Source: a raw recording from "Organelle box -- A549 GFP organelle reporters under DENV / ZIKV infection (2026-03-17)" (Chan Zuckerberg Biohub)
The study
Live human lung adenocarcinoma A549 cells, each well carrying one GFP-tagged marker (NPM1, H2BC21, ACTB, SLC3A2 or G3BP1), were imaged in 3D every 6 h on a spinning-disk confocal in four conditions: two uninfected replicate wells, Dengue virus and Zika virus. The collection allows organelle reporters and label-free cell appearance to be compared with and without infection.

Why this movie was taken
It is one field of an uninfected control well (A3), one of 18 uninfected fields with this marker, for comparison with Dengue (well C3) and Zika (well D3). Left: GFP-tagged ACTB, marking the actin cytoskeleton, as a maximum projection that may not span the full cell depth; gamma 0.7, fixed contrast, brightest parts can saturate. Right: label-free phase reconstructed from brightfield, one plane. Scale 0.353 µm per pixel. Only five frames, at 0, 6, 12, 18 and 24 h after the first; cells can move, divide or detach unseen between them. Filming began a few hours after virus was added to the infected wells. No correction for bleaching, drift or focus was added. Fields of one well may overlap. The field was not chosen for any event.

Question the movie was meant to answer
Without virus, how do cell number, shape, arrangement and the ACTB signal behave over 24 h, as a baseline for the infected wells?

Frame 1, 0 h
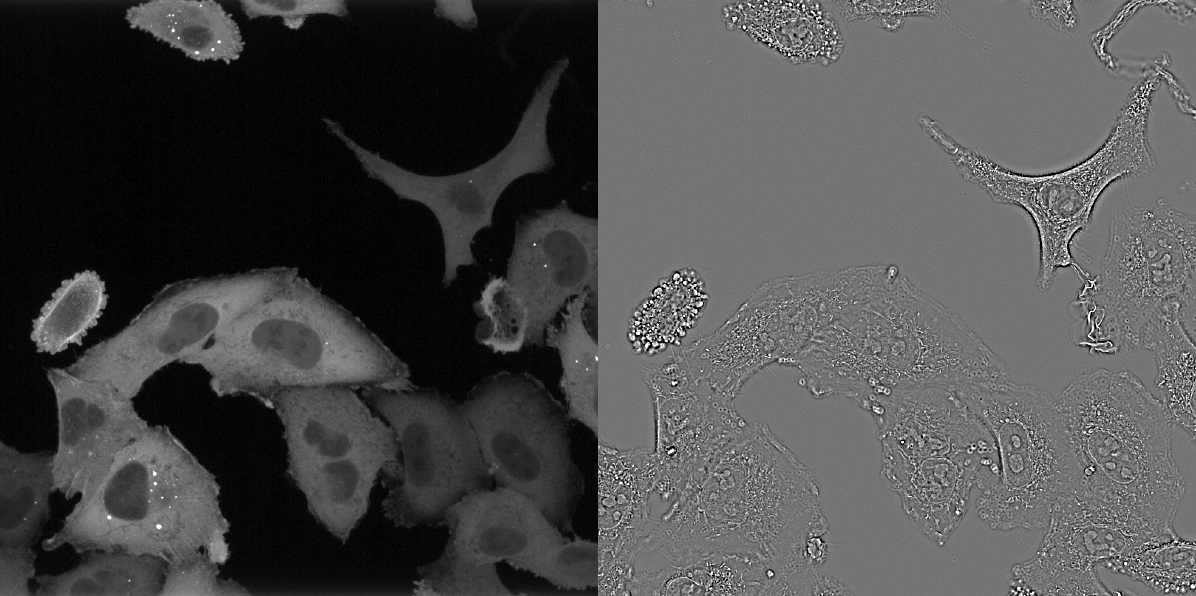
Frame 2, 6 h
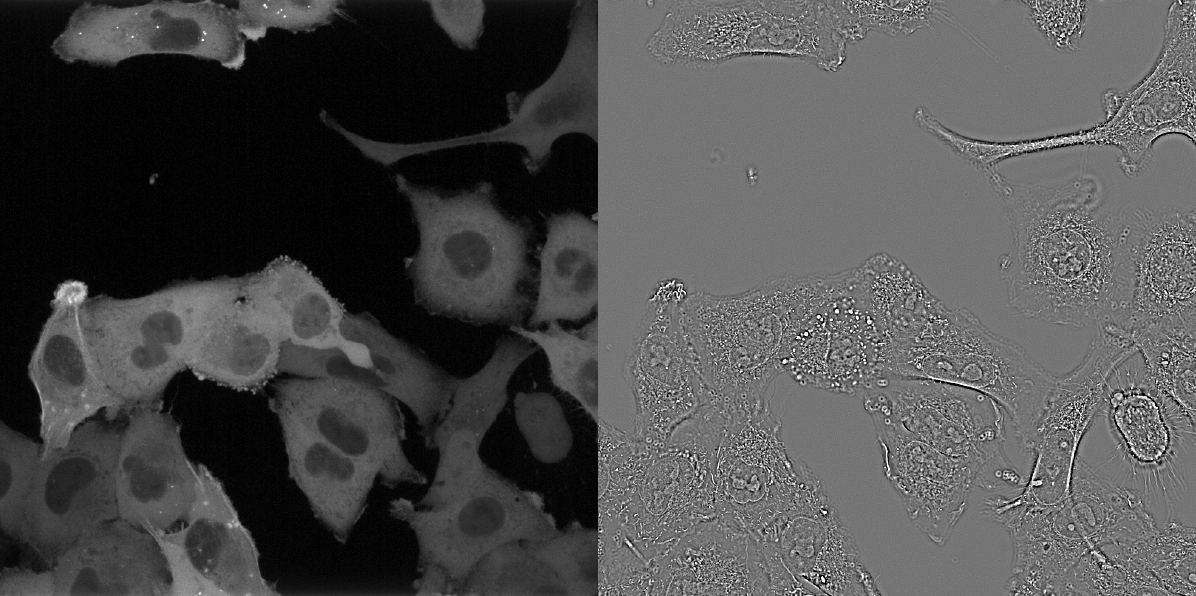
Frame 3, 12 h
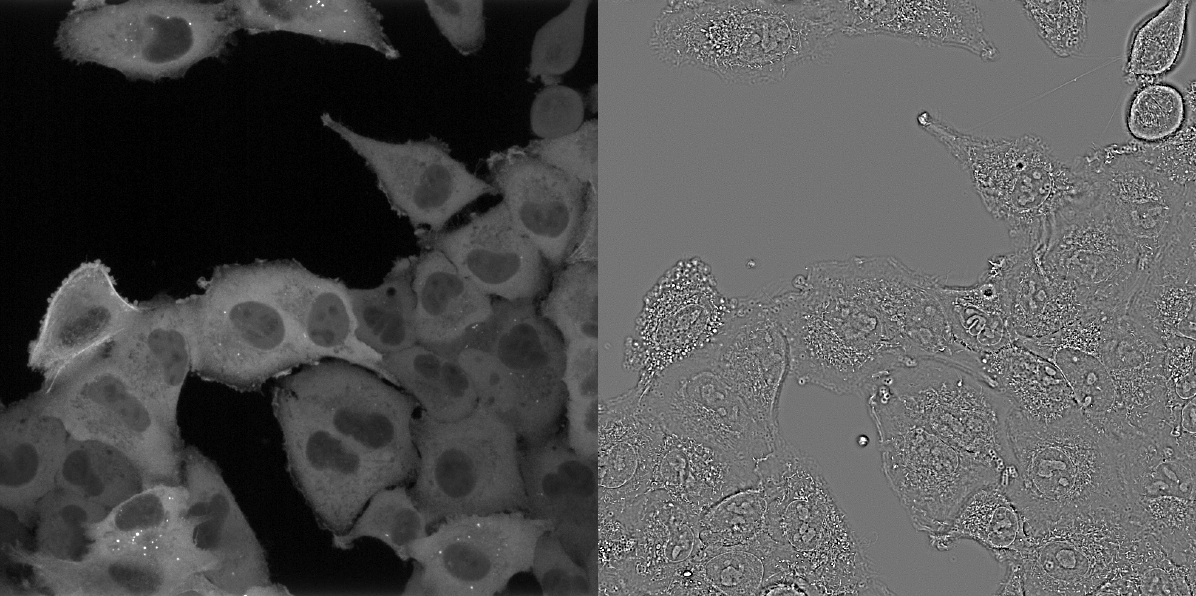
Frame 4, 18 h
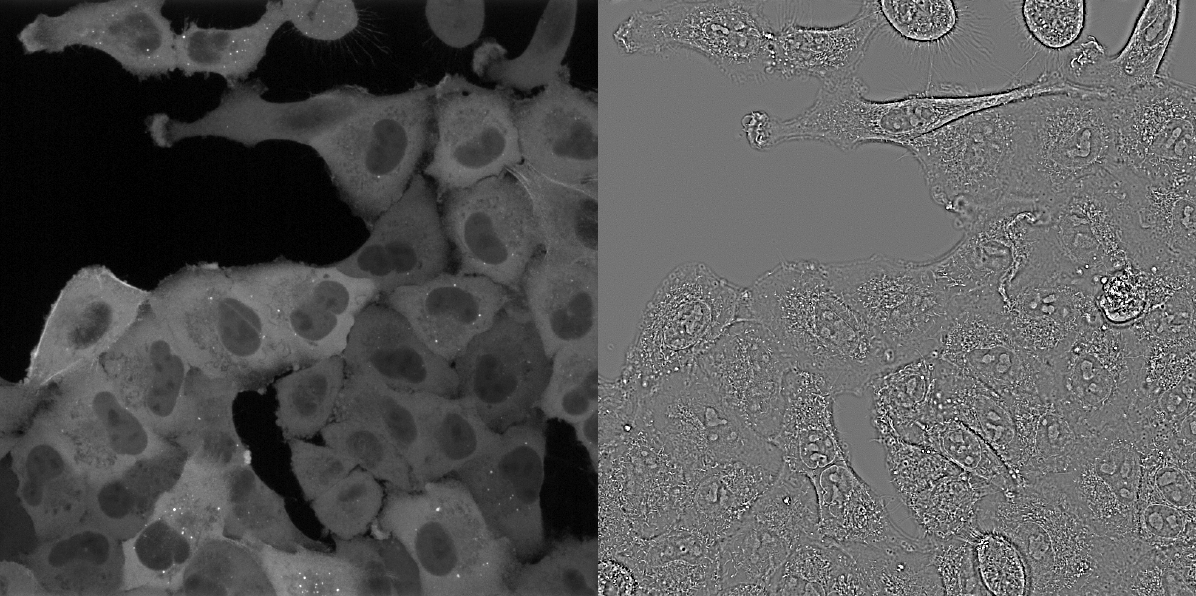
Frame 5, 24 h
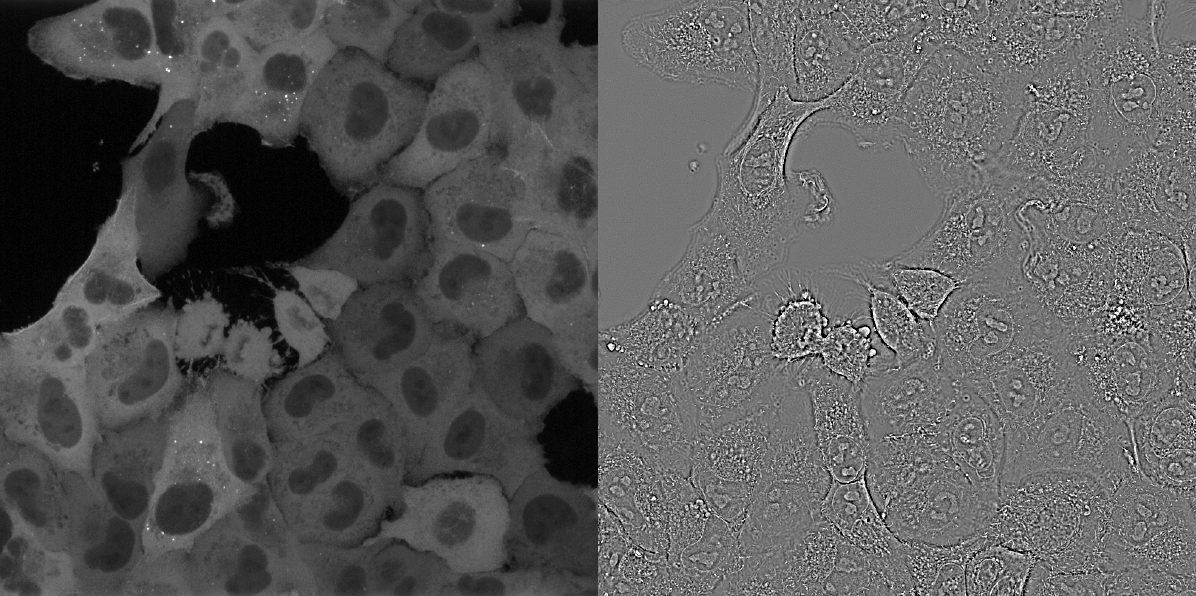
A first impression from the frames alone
Rounding sisters open a gap but seem to leave their former free edge marked by ACTB-positive dots and fibres. At 18 h two bright, flat cells line the bay with a continuous margin. At 24 h compact pairs lie lower down, fine ACTB threads run out from them, and a row of small ACTB dots lies about where the old margin was, with a faint arc in phase. Mitotic cells are known to keep retraction fibres on their old adhesions. The inference is that the whole free margin, not only scattered fibres, survives as a footprint that could guide respreading. Local division would then reopen a closing sheet briefly while reserving the space. The notes describe the pairs but not the preserved edge.

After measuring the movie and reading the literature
Dividing edge cells leave threads near old border
When two cells at the edge of a gap rounded up and divided, they pulled back but left actin-containing threads and patches that stop near where their edge had been six hours earlier, a patchy trace of a kind already well known in dividing cells.

What cannot be tested comes first. The film ends before the daughters respread and its frames are six hours apart, so neither guidance nor reserving of space can be judged. The divisions were not filmed; descent of the pairs rests on position and brightness. Drift between 18 and 24 h could not be measured.

What is seen is one event. At 18 h two bright, flat A549 cells line the bay with an unbroken edge. At 24 h two compact pairs occupy their place: one blebbing with facing dark plates, as in late anaphase or telophase, and one of two separate small cells. Their bodies lie a median 20 µm behind the old edge, and threads, dots and patches cross the vacated strip in GFP and in phase. Over all columns the outermost signal lies a median 1.8 µm (GFP) or 1.1 µm (phase) inside the old edge, within 2.1 µm in 59% and 62%. Nothing above the GFP threshold lies 3-12 px outside it.

The claim that the whole margin survives does not hold up. The GFP closeness comes mostly from one patch and one strip, either of which may partly be thin lamella; without them only 8% of columns are within 2.1 µm. Individual threads on the left mostly end 1.4-3.5 µm inside the edge or farther in, with empty spaces between. Phase gives better coverage, but 40% of columns on the left stretch still miss a 4.2 µm tolerance. Fine contour following is not significant (15% of shifts do as well).

Fibres beside mitotic-looking cells appear in 5 of 5 other movies. The match to an outline six hours older was examined in two cells. In uninfected1_4 it holds loosely (median 0 px, 40% within 6 px, contour r=0.55, no shift as good). In uninfected2_6 it fails: fibres sit only at corners, some run past the earlier outline, and the long sides are bare. The latter may have moved before rounding, which the main event could have done too.

The maximum projection could overlay structures at different heights and gamma lifts dim threads, but neither makes matching phase fibres.

No source paper exists. The nearest known work, PMC10165398, measured the distance from interphase edge to fibre limit and found that tips largely stay put in mitosis. PMC7614879 reports daughters re-occupying the mother's footprint along these fibres. This is an ordinary, patchy example of mitotic retraction fibres; only the gap-edge setting differs.

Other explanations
1. Thin lamella or process of another cell: unlikely for the separate radial threads (under 5%), but about 30% for part of the patch at x 225-256 and the strip at x 268-292, which carry most of the GFP closeness score.
2. Fibres from a retreating or detaching interphase cell (about 3%): seen beside a dying-looking cell in ZIKV_1, but the paired anaphase/early-G1 look favours division.
3. New filopodia of respreading daughters (about 5% as main source): single threads cannot be excluded at 6 h spacing; nothing beyond the old edge argues against it.
4. Drift or edge movement before rounding: not measurable here. The edge may have moved between 18 h and rounding, as it evidently did in uninfected2_6, so closeness could be partly coincidental.
5. Display or projection: the GFP maximum projection flattens height, so it cannot prove that threads touch the substrate and could lay a process at another height over the gap; gamma 0.7 makes dim threads look brighter. Neither would create matching fibres in the single-plane phase panel. Image averaging is not involved; 6 h sampling hides the division.

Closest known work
Nearest, PMC10165398 (opened at passages): HeLa; measured distance between the interphase edge and the limit of retraction fibres after rounding (Figure 1D-E per caption, figure not viewed); tips largely remain in place in mitosis, giving memory of the mother footprint, but slip after Accutase. Same: the quantity measured here. Differs: HeLa, time-resolved, not a pair beside a gap.
PMC7614879 (opened at passages): MCF10A; says daughters respread along retraction fibres to re-occupy the mother's footprint and quantifies overlap; Ras severs fibres. Differs: mainly isolated cells, no free sheet edge.
PMC4910015 and PMC7521479 (abstracts only): edge retraction, retraction fibres and spindle orientation.
Left as new: only the setting, two neighbours dividing together at a gap edge, and the untested idea of reserving space; two gap-closure searches found no paper on it.

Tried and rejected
Drift by block matching and whole-field correlation: no stable 18-24 h shift. First front measurement used a GFP background box containing a neighbour (threshold 38, median 32 px inside) and a loose phase threshold; redone with clean background. Dividing the edge into stretches then showed that the GFP score is carried by two patches, so the observation is lowered from confirmed to partly confirmed. Mother/daughter brightness accounting failed at segmentation. Sister relation of the two mothers unresolved. The uninfected1_4 edge test failed from contaminated background and was rerun; its front has a 5-95% spread of -18 to 15 px, and some signal outside the edge comes from a neighbour in the crop or longer fibres. My earlier "none clearly seen" for uninfected2_6 was wrong: full resolution shows corner fibres. Uninfected2_7 frames 3-4 cannot test edge memory because the gap outline had changed.

